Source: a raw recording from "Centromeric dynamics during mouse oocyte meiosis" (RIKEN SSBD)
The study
The collection holds confocal time-lapses of mouse oocytes in meiosis, concerning SUMO, PIAS ligases, Sgo2 and PP2A at centromeres, and centromeric cohesion.

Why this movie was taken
It is one of several recordings of oocytes expressing a dominant-negative PIAS fused to a Rec8 fragment and CENP-C, which tethers it to kinetochores. Here the fragment is, by its name, non-cleavable (nc); sister recordings use the cleavable version. Left panel: fluorescence, a maximum projection of 10 planes 2.6 µm apart; green is mNeonGreen on the fusion, magenta is H2B-mCherry (chromosomes). Right panel: transmitted light, middle plane only. The field is 30 µm (0.119 µm per pixel). 147 frames, about 6.02 min apart, run from 0 to 879 min; the stage at time 0 is not recorded. Four frames are missing and black. Jumps of the whole field are probably the microscope re-centring. Images are smoothed, gamma 0.8, with one fixed contrast per channel for this movie, so a weak channel can show mostly background; bleaching is uncorrected. The projection hides depth. The recording was not chosen for what it shows and may be uneventful.

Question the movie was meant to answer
Where and when is the tethered fusion seen, and how do the chromosomes behave over time in an oocyte expressing the non-cleavable version?

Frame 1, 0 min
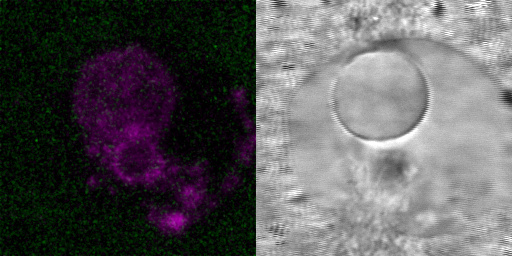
This is a fully grown mouse oocyte still arrested in prophase I, with its nucleus, the germinal vesicle, intact. Transmitted light shows clear nucleoplasm inside a smooth boundary against granular cytoplasm, with a large nucleolus about 11 µm wide. H2B-mCherry marks decondensed chromatin as a diffuse veil over that nucleolus, a rim around a second, smaller one, and brighter clumps elsewhere, some probably along the nuclear edge. No individual bivalents are visible.

Normally, CDK1 activation breaks down the envelope, chromosomes condense, and the spindle aligns the bivalents. At anaphase I, separase cleaves the cohesin subunit Rec8 along the arms, separating homologues, while Sgo2-PP2A keeps pericentromeric Rec8 dephosphorylated and uncut, so sister chromatids stay joined until meiosis II.

The experiment places dominant-negative PIAS, a SUMO ligase, at kinetochores through CENP-C. The Rec8 fragment presumably serves as a separase-sensitive link: the cleavable version could be released at anaphase, whereas this non-cleavable one should stay, prolonging interference with centromeric SUMOylation.

The fusion is not yet detectable at centromeres: mNeonGreen shows only scattered speckle, without discrete foci. It may not have accumulated yet, or may be too weak to see at this contrast. Whether the oocyte will resume meiosis cannot be judged yet.

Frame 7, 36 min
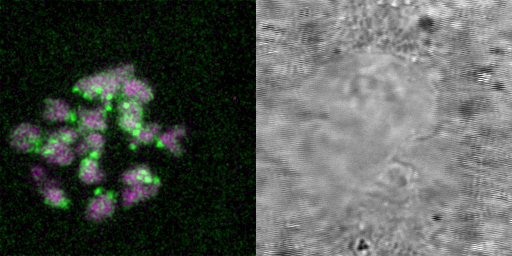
The oocyte has left prophase arrest: its germinal vesicle breaks down and its chromatin condenses into chromosomes. The large nucleolus shrinks to under 10 µm by 6 min and is gone by 12 min, along with the clear nuclear boundary, as expected when CDK1 activity rises and nucleoli disassemble. At 12 min H2B-mCherry still shows a tangled chromatin network; by 30 min there are compact bodies, probably bivalents, some overlapping in projection. They remain scattered at 36 min, with no metaphase plate.

The fusion now loads at kinetochores. mNeonGreen is barely above background at 12 min but by 30 min forms bright foci, many at chromosome ends, where mouse telocentric centromeres lie. Weaker signal also covers the chromosome bodies, so targeting is not exclusively centromeric. Because loading follows nuclear breakdown, the envelope may have kept a dilute cytoplasmic pool from the centromeres; mitotic-type phosphorylation promoting CENP-C binding is another possibility.

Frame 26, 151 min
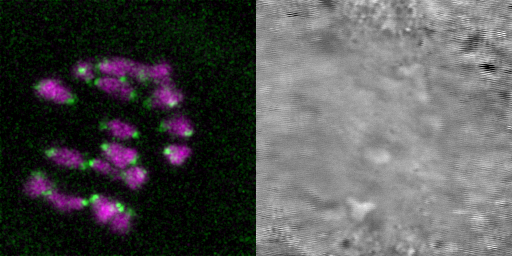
The oocyte has moved into prometaphase I, and its bivalents are starting to biorient. By 72-96 min the crowded chromosomes have spread into separate bodies around a chromosome-poor centre, with many kinetochore foci facing inward. In mouse oocytes, a microtubule ball typically forms there and carries chromosomes on its surface; microtubules are unlabelled here, so that is inferred.

From about 114 min, more bivalents lie lengthwise with a focus at each end, and by 151 min several elongated ones share roughly the same oblique axis. Homologous kinetochores are probably being pulled toward opposite poles of an elongating spindle while arm cohesion holds the pair together. Other bivalents are not yet clearly oriented, and no compact plate exists.

The fusion becomes more centromere-restricted: its haze over chromosome bodies largely fades by 114 min, while the foci persist, somewhat dimmer. Bleaching may contribute, but the change in distribution suggests loss from the arms. Chromosome behaviour so far gives no clear sign of disruption.

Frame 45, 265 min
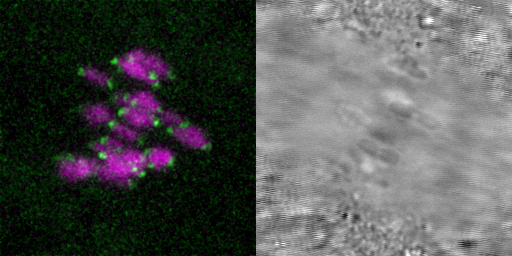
The bivalents are congressing toward the spindle equator, but they do not hold a stable plate. Between 151 and 205 min their ring-like spread gives way to a central group with several stragglers. By 229 min most lie side by side in a band, long axes parallel and kinetochore foci at opposite ends, as expected when homologues are pulled toward opposite poles against intact arm cohesion. The order is temporary: at 247 min one bivalent sits several µm off the band toward one pole, and at 265 min it lies nearer but still outside, while the band is more irregular.

Such excursions probably reflect attachments still being made and corrected, which is slow in normal mouse oocytes too; about four hours after nuclear breakdown, they are not evidence of a PIAS effect. Transmitted light shows a smooth, granule-poor zone around the chromosomes, probably the spindle region.

The fusion persists as paired foci about as bright as at 151 min, while its haze over the chromosome bodies keeps falling. The centromeric pool is therefore the stable one. No homologues have visibly separated.

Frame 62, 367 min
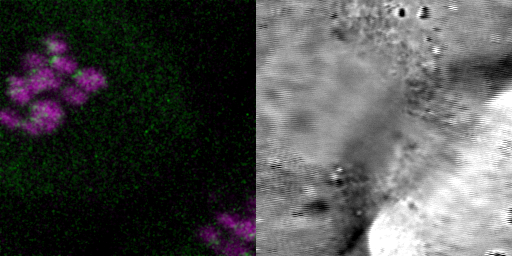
The oocyte has gone through anaphase I, and fast: its bivalents are still joined at 355 min, and by 361 min they have split into two chromosome groups about 19 µm apart along the earlier bivalent axis, reaching about 28 µm by 367 min. Arm Rec8 has therefore presumably been cleaved by separase, so the tethered construct did not block homologue separation. No chromosome visibly lags between the groups at 361 or 367 min.

Until 349 min the bivalents alternated between parallel order and a staggered band with outliers, so anaphase began from a loose plate. It came about 5.8 hours after nuclear breakdown, near the 6-7 hours of two oocytes recorded the same day with this construct and its cleavable version; a weakened checkpoint is possible, but one cell cannot show it. The cell edge appears near the spindle by 349 min, and the distal group now lies beyond a dark, granular margin, probably in a forming polar body.

The non-cleavable fusion travels with the homologues: both groups carry foci at 361 min. The foci look smeared and fainter than at 355 min, but the fusion signal per H2B on the retained set does not fall. Rapid movement during imaging explains the weaker foci better than release from kinetochores.

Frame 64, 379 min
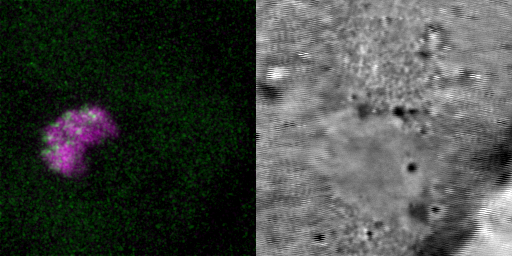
The oocyte is finishing anaphase I: the chromosomes it retains are gathering into one compact mass, with kinetochores leading and arms trailing. At 367 min H2B-mCherry still marked separate lobes over more than 12 µm. They draw closer by 373 min, and by 379 min they form a crescent about 9 µm across, concave toward the side where the sister set went. Central chromosomes leading while those at the rim trail would give this curvature, although it could also be a tilted ring in projection. No chromosome visibly lags behind the retained group.

The fusion shows many small foci, mostly along the convex, poleward edge, so the non-cleavable version stays at kinetochores through homologue separation. Its total signal on this set rises by about a third from 367 to 379 min, while total H2B-mCherry does not. Some fusion is therefore probably joining the chromosomes as anaphase ends, although changing depth may contribute.

The other set has left the field, probably through re-centring and further separation, so completion of polar body extrusion cannot be judged.

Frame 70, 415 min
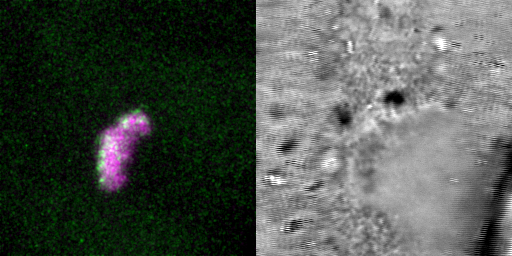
The oocyte is in telophase I, and its retained chromosomes have drawn into one compact plate without reopening into an interphase nucleus. H2B-mCherry goes from a crescent over 5 µm thick to a bent band about 3.5 µm thick and 10 µm long. Its signal also becomes more intense, through tighter packing, a turn toward edge-on view, or both. The turn is likely, because fusion foci scattered over the mass at 385 min later line up mostly along one edge, which favours the tilted-plate reading of the earlier crescent.

Those kinetochores still face mainly away from the departed set. This is the anaphase I arrangement; on a bioriented metaphase II plate, foci would lie on both faces. A smooth, granule-poor zone, probably the remaining spindle midzone, stretches from the chromosomes toward the cell edge.

The non-cleavable fusion is gaining on the chromosomes: between 379 and 415 min its total signal there rises almost 1.8-fold, against about 1.2-fold for H2B-mCherry, and it spreads as a haze over the mass as well as in foci. Packing alone would not do that. The low CDK1 activity expected between the two divisions may favour chromatin binding, but that is a guess. No sister chromatids visibly split, and the polar body remains out of view.

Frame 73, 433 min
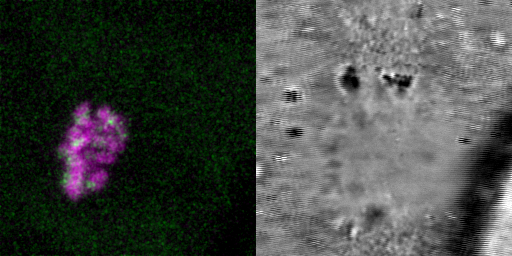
The oocyte is probably leaving its brief telophase I arrangement and entering prometaphase II, with its retained chromosomes loosening from the compact plate. The mass keeps its bent shape at 421 min, broadens and develops a gap by 427 min, and by 433 min is about 8 by 11 µm, with separate lobes around H2B-poor spaces and a dimmer H2B-mCherry signal. They stay condensed and form no nucleus, as expected when CDK1 activity recovers and meiosis II begins without DNA replication. A plate turning its face toward the viewer could contribute, showing a ring, but protruding lobes and deep gaps suggest that chromosomes are also moving apart.

The non-cleavable fusion's haze over the chromosomes recedes as they loosen: its total signal there drops by about a quarter from 415 to 433 min while total H2B-mCherry does not fall, leaving small foci. This fits binding to chromosome bodies being favoured only between the divisions. The foci no longer line one edge but lie throughout the group, so the anaphase I polarity is being lost, through kinetochore reorientation, tilt or both. The lobes are too crowded to count or to tell paired sisters from single chromatids, so pericentromeric cohesion cannot be judged yet.

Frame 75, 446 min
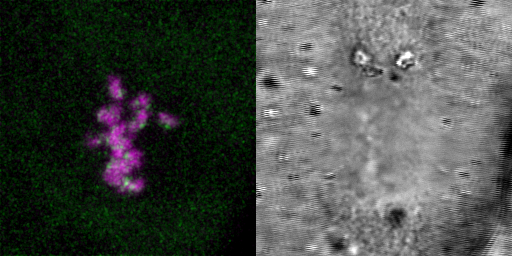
The oocyte is now clearly in prometaphase II: individual chromosomes break away from the group while the rest begin to gather into a line. By 440 min one lies about 2 µm off the side facing the cell edge and another protrudes from one end. By 446 min a smaller, fainter body also projects from the opposite side, and the group narrows to an irregular column. Plate rotation alone would not detach chromosomes, so the previous note's reading is strengthened. The column lies across the smooth, granule-poor zone, so it could be an early metaphase II plate on a rebuilding spindle, with outliers probably pulled by unstable, one-sided attachments.

The fusion persists weakly on many chromosomes, including the detached one nearest the cell edge, about 80-100 min after homologue separation. That body is short, about 2.3 µm, and at 440 min seems to carry two foci, which would suit paired sisters. The faint one could be a single chromatid or a tilted pair, so premature loss of pericentromeric cohesion is possible but not shown.

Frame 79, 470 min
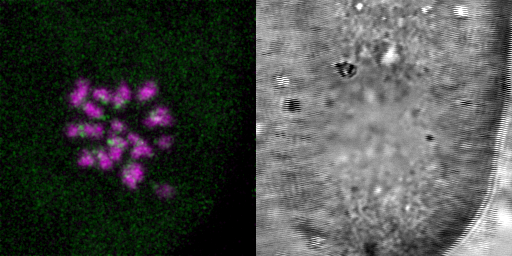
The oocyte stays in prometaphase II, and its chromosomes spread out instead of completing a plate. The column starts to open at 452 min, and by 470 min separate bodies are scattered over about 13 by 14 µm, within the still granule-poor zone. The column was therefore not a settled metaphase II plate. Unstable attachments on a rebuilding spindle would disperse chromosomes this way; because the column was already about 14 µm long, a loose plate turning toward face-on probably contributes too.

The spread gives the first useful test of cohesion. I count roughly 16-20 bodies, with some overlap, close to the 20 sister pairs expected and far from 40 loose chromatids. One shows two lobes with fusion foci between them, as in sisters joined only at their centromeres with arms splayed. Most pericentromeric cohesion has thus probably survived anaphase I, although small, faint bodies could be single chromatids or pairs out of focus.

The fusion persists as small foci on many chromosomes.

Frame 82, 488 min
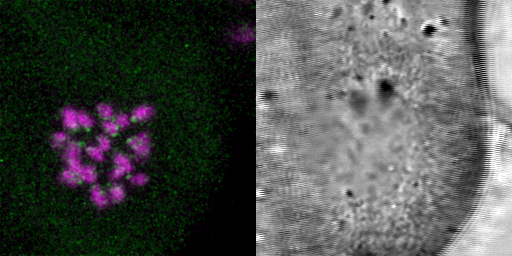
The oocyte remains in prometaphase II, with its chromosomes drawing in slightly but not forming an edge-on plate. The furthest outlier closes from about 4 µm to 2.5 µm from its nearest neighbour by 488 min. Most others keep their relative places, so the spread of the last note is a fairly stable arrangement. Several outer chromosomes have fusion foci toward the centre and arms outward, as expected of chromosomes ringing a spindle viewed near its axis, though spindle orientation is a guess.

One body opens into two lobes at 476 min; by 482 min these are separate, each with its own foci, and they stay about 2 µm apart. Sister chromatids may have parted there, but two overlapping chromosomes coming apart would look the same. Elsewhere there is no wave of separation.

A blurred H2B-mCherry mass now appears beyond the oocyte margin, in a neighbouring compartment: probably the departed set in the first polar body, which supports its extrusion.

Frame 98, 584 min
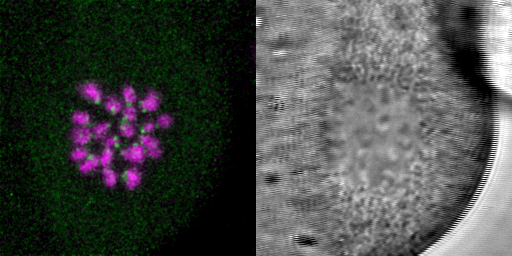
The oocyte appears to be settling into metaphase II, probably with its chromosomes in a plate seen along the spindle axis. They stay in a rosette for over 90 min, widest at about 14 µm around 518 min and about 12 by 13 µm by 584 min. Transmitted light, a single plane, shows chromosome-sized mottling across the granule-poor zone, as expected if many chromosomes share one plane; the absence of an edge-on plate therefore no longer argues for prometaphase. A small body at the rim drifts in and out until 566 min but has no distinct gap by 584 min, so late attachments may still be correcting.

Pericentromeric cohesion largely persists more than 3.5 hours after anaphase I: I count about 19-20 bodies, matching the expected 20 sister pairs. Earlier parting of two lobes has not spread.

The non-cleavable fusion still marks small foci, often on chromosomes' inner ends, with arms outward. Without detectable sister loss, stable metaphase II arrest is plausible.

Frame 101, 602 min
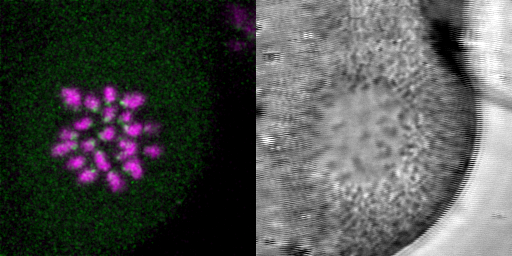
The oocyte holds its metaphase II-like arrangement, with chromosomes still making small adjustments at the rim. The rosette remains about 12-13 µm across, and chromosome-sized spots still share one plane of the granule-poor zone in transmitted light, which supports a plate viewed along the spindle axis. On the side facing the cell edge, one body stays noticeably fainter from 590 min, and another moves out from its neighbours by 596 min and remains apart at 602 min. The late rim corrections suggested earlier therefore continue; the fainter body may lie at a different depth, off the plate, or be a single chromatid.

Pericentromeric cohesion still appears largely intact. With less overlap, I count about 20 bodies at 602 min, including the faint one, as expected for 20 sister pairs, and no wave of splitting.

The non-cleavable fusion persists as small foci, many at chromosomes' inner ends, about four hours after anaphase I. The probable polar body chromatin comes back into view beyond the oocyte margin.

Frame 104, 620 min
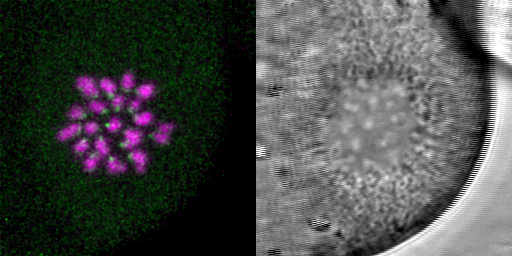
The oocyte remains in a metaphase II-like state, with one late adjustment at the plate's rim and no anaphase II. On the side facing the cell edge, the faint body and its detached neighbour, about 2.7 µm apart at 602 min, draw together by 608 min and form a two-lobed body, with lobes about 1 µm apart, at 620 min. They may be two chromosomes being pulled in and overlapping in projection, or sister chromatids whose splayed arms have come closer. I count 19 bodies with the pair as one and 20 as two, which slightly favours two chromosomes. Either way, the faint body looks less like a stray chromatid, and cohesion elsewhere appears intact.

In transmitted light the chromosomes turn from dark to bright spots together at 620 min, as expected when a shared plane shifts through focus, which strengthens the face-on plate reading.

The non-cleavable fusion persists as small foci, often at the chromosomes' inner ends.

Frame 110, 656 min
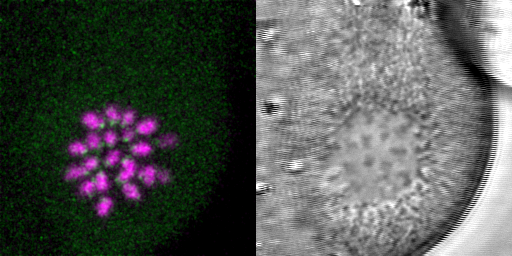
The oocyte remains in a metaphase II-like arrest, but its plate still fails to hold a few rim chromosomes. The two bodies facing the cell edge part again by 626 min and end about 4 µm apart, so the approach reported at 620 min was a temporary excursion rather than capture. Both fade, vanish from the projection at 650 min, just when the plate leaves focus in transmitted light, and return dim at 656 min. They probably lie at a different depth, off the plate toward a spindle pole. A third chromosome moves outward at the rim by 632 min and stays there, perhaps through one-sided attachment.

Counting both faint bodies separately gives about 20 at 644 and 656 min, which favours two sister pairs over one split pair, though their small size still allows single chromatids. Elsewhere cohesion looks intact.

The non-cleavable fusion persists as weak foci about five hours after anaphase I.

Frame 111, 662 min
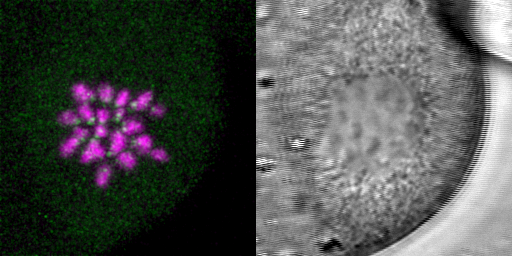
The oocyte remains in a metaphase II-like arrest, and its two outlying chromosomes now look more like whole sister pairs than stray chromatids. Both bodies facing the cell edge recover much of their H2B-mCherry signal at 662 min. The one that lies further from the granule-poor zone's centre is now an elongated body about 2 µm long, close to its neighbours in size. Their earlier dimness was therefore probably mostly depth, as the last note suggested. They are still not captured: the two lie about 5 µm apart, one nearer its closest neighbour and the other further from its own, so each probably moves on its own attachments. The third rim chromosome also stays out.

I count about 19 bodies, with overlap, so sister cohesion still appears largely intact, and there is no anaphase II.

The non-cleavable fusion's foci look crisper, mostly at the chromosomes' inner ends. A focus change along with the field shift would explain that without new loading.

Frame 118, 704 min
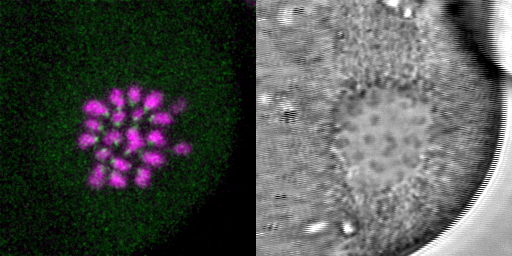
The oocyte remains in its metaphase II-like arrest, and its plate becomes more orderly while two chromosomes stay uncaptured. By 704 min the main group forms an evenly spaced array, with the lower-rim protrusion of 662 min largely absorbed. Transmitted light shows many separate chromosome-sized spots sharpening together in the granule-poor zone, the clearest support yet for a plate viewed along the spindle axis.

Of the two outliers facing the cell edge, one moves over 4 µm from its nearest neighbour by 668 min, returns to about 3 µm and brightens by 686 min, then fades again. The other drifts from about 2.5 to 3.5 µm away. Neither has an obvious spot in the plate's transmitted-light plane, so both probably lie off the plate, with unstable attachments.

I count about 20 bodies, so most sister cohesion appears intact, with no anaphase II. The non-cleavable fusion persists as small foci, mostly at inner ends, nearly six hours after anaphase I.

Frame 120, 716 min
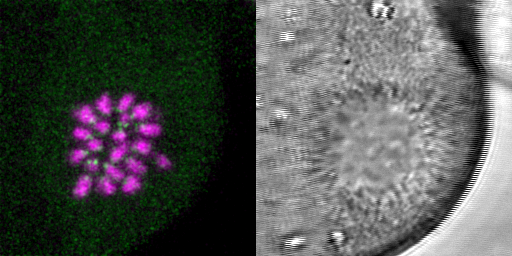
The oocyte stays in its metaphase II-like arrest, while its two outlying chromosomes now behave differently. The one lower on the side facing the cell edge shifts about 1 µm relative to the plate. It brightens into a body about 2 µm long but is not clearly captured. The other, faint at 704 min, is no longer distinct. It may have left the imaged depth, since the plate also blurs in transmitted light, or slipped behind a rim chromosome; one brightening as the other fades suggests different depths.

The array keeps its order, with no anaphase II. An elongated central body now looks like two, so I count about 20 bodies without the missing outlier, or 21 with it. One sister pair may therefore have parted, weakening the earlier case for both outliers being whole pairs, although a splayed chromosome or overlap could explain the extra body. Most cohesion clearly holds.

The non-cleavable fusion persists as foci between chromosomes, some appearing paired, as expected of sister kinetochores in a slightly tilted plate.

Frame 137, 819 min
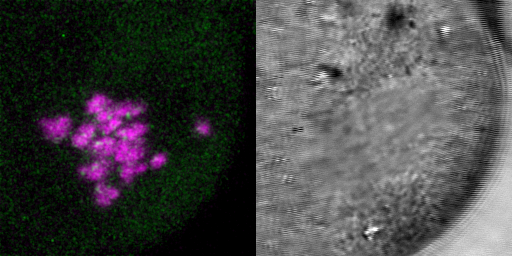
The metaphase II-like arrest continues, but the spindle has probably tilted from end-on toward side-on, and several chromosomes are clearly off the plate. The array is still evenly spaced at 753 min. From 771 min it crowds together, and by 819 min it is an irregular, overlapping group. Over the last two frames the granule-poor zone lengthens obliquely and becomes faintly streaked, as expected of a spindle coming into the viewing plane. Some bodies now look broad or two-lobed, perhaps sister pairs turned side-on.

The missing outlier was probably the faint rim body that returns at 735 min and fades again. At 777 min a body sits about 3.5 µm from its nearest neighbour on the side of the cell edge; the gap grows to about 5 µm at 783 min and 9.5 µm at 807 min, then is about 6.5 µm at 819 min. If it is the same chromosome, tilt may be exposing its position near a pole, but so large a change probably includes real movement away from the plate. A smaller body leaves the opposite end of the rim briefly at 783-789 min, and another has separated on the far side by 819 min.

At 753 min I count 20 bodies with the central rod as one, which weakens the earlier case for a split pair. Later counts are unreliable, but no anaphase II is visible. The fusion's foci persist, weakly, over seven hours after anaphase I.

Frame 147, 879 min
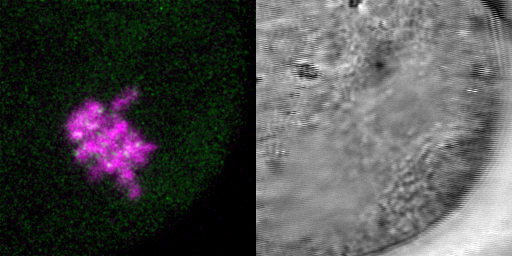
The oocyte draws its most distant stray chromosomes into a more compact metaphase II plate, but does not hold every chromosome there. The left and small right outliers merge with the group by 831 and 837 min. The distant one holds about 7 µm off the group's edge until 831, then is about 5 µm off at 837, 2 µm at 843, beside the group at 849, and no longer distinct at 861. That is about 0.4 µm per minute between 831 and 843 min. A spindle tilting side-on should expose a polar chromosome, so its approach is probably real congression, late but fairly fast; the tilt favoured earlier was only part of the story.

By 867 min many bodies lie parallel along the lengthened granule-poor zone, and by 879 min they form a thick band across it, as expected of a plate seen more side-on. Straying continues: a body at the band's lower end lies about 2 µm clear of it at 873 min and adjoins it again at 879 min, and a faint rod still projects toward one pole.

No anaphase II occurs before recording ends. Crowding prevents counting, so late cohesion is untested, though sisters show no mass separation. The non-cleavable fusion persists as weak foci almost nine hours after homologues parted.

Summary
A mouse oocyte separates homologues by cleaving arm cohesin, while protected pericentromeric cohesin keeps sister chromatids paired until meiosis II. This oocyte began in prophase I with an intact germinal vesicle (0 min). Its nucleolus and nuclear boundary were gone by 12 min, and compact chromosomes carried fusion foci by 30 min. Bivalents biorientated slowly (114-265 min), alternating between orderly and loose plates. Homologues separated between 355 and 361 min; the retained set, with kinetochores leading, formed a crescent at 379 min and a compact band by 415 min.

Without rebuilding a nucleus, the chromosomes loosened (433 min), dispersed (470-488 min) and settled into a metaphase II-like rosette, probably a plate seen end-on (584-753 min). Chromatin beyond the oocyte margin at 488 min was probably in the first polar body. Outlying chromosomes repeatedly left the plate. The spindle then probably tilted, the most distant stray rejoined (837-849 min), and by 879 min the plate was a thick band with rods still projecting. No anaphase II occurred.

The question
The movie answers partly. The fusion is undetectable at 0 min and marks kinetochores by 30 min. It also covers chromosome bodies, most strongly around 42 min; about two thirds of that haze is gone by 114 min. Foci lie at opposite ends of bivalents (229 min), on both homologue groups as they part (361 min), along the poleward edge (379 min), and often at inner chromosome ends in meiosis II (488, 656 min). The fusion signal per chromosome does not fall at anaphase I. It rises in telophase (379-415 min), recedes as chromosomes loosen (433 min), and the foci then stay at roughly steady brightness until about 780 min, remaining weakly visible to 879 min. In the cleavable oocyte recorded the same day, the chromosome signal drops by about a third at anaphase and its foci are then much closer to background. This fits separase release of the cleavable version, but a second cleavable oocyte keeps weak foci, so the contrast is not absolute.

Homologues separated without visible laggards. About 20 bodies at 656 min suggest that most sisters stayed paired, though a few single chromatids cannot be excluded, and crowding prevents a late count. The cleavable oocyte also separates its homologues and reaches a meiosis II group, so no gross defect here is tied to non-cleavability. Any effect of PIAS inhibition needs oocytes without the dominant negative.

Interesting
1. The metaphase II-like plate did not hold every chromosome: rim bodies strayed for hours (590-716 min), one reached about 9.5 µm from its nearest neighbour (807 min) before approaching the group at 837-849 min, and another came off briefly at 873 min. Cleavable and other non-cleavable oocytes show stray meiosis II chromosomes too, so non-cleavability is not needed; PIAS inhibition, phototoxicity or normal variation could be responsible. The excursions are fairly certain, the cause is not. Test: track kinetochores and microtubules in 3D, with uninjected controls, and assay cold-stable fibres.

2. The fusion reached kinetochores only around nuclear breakdown, as in sister recordings, and its chromosome-body haze faded in prometaphase I, returned in telophase I and faded again. The envelope may exclude it at first, and chromatin binding may be stronger when CDK1 activity is low. Timing is clear, mechanism speculative. Test: add a nuclear localisation signal, inhibit CDK1 acutely, and measure turnover by FRAP.

3. Anaphase I began from a loose plate about 5.8 hours after nuclear breakdown. Two same-day oocytes took about 6-7 hours, so this one is only slightly early; all carry dominant-negative PIAS, so a weakened spindle checkpoint remains possible with low confidence. Test: compare Mad2 loss, securin destruction and nocodazole arrest between constructs and controls.

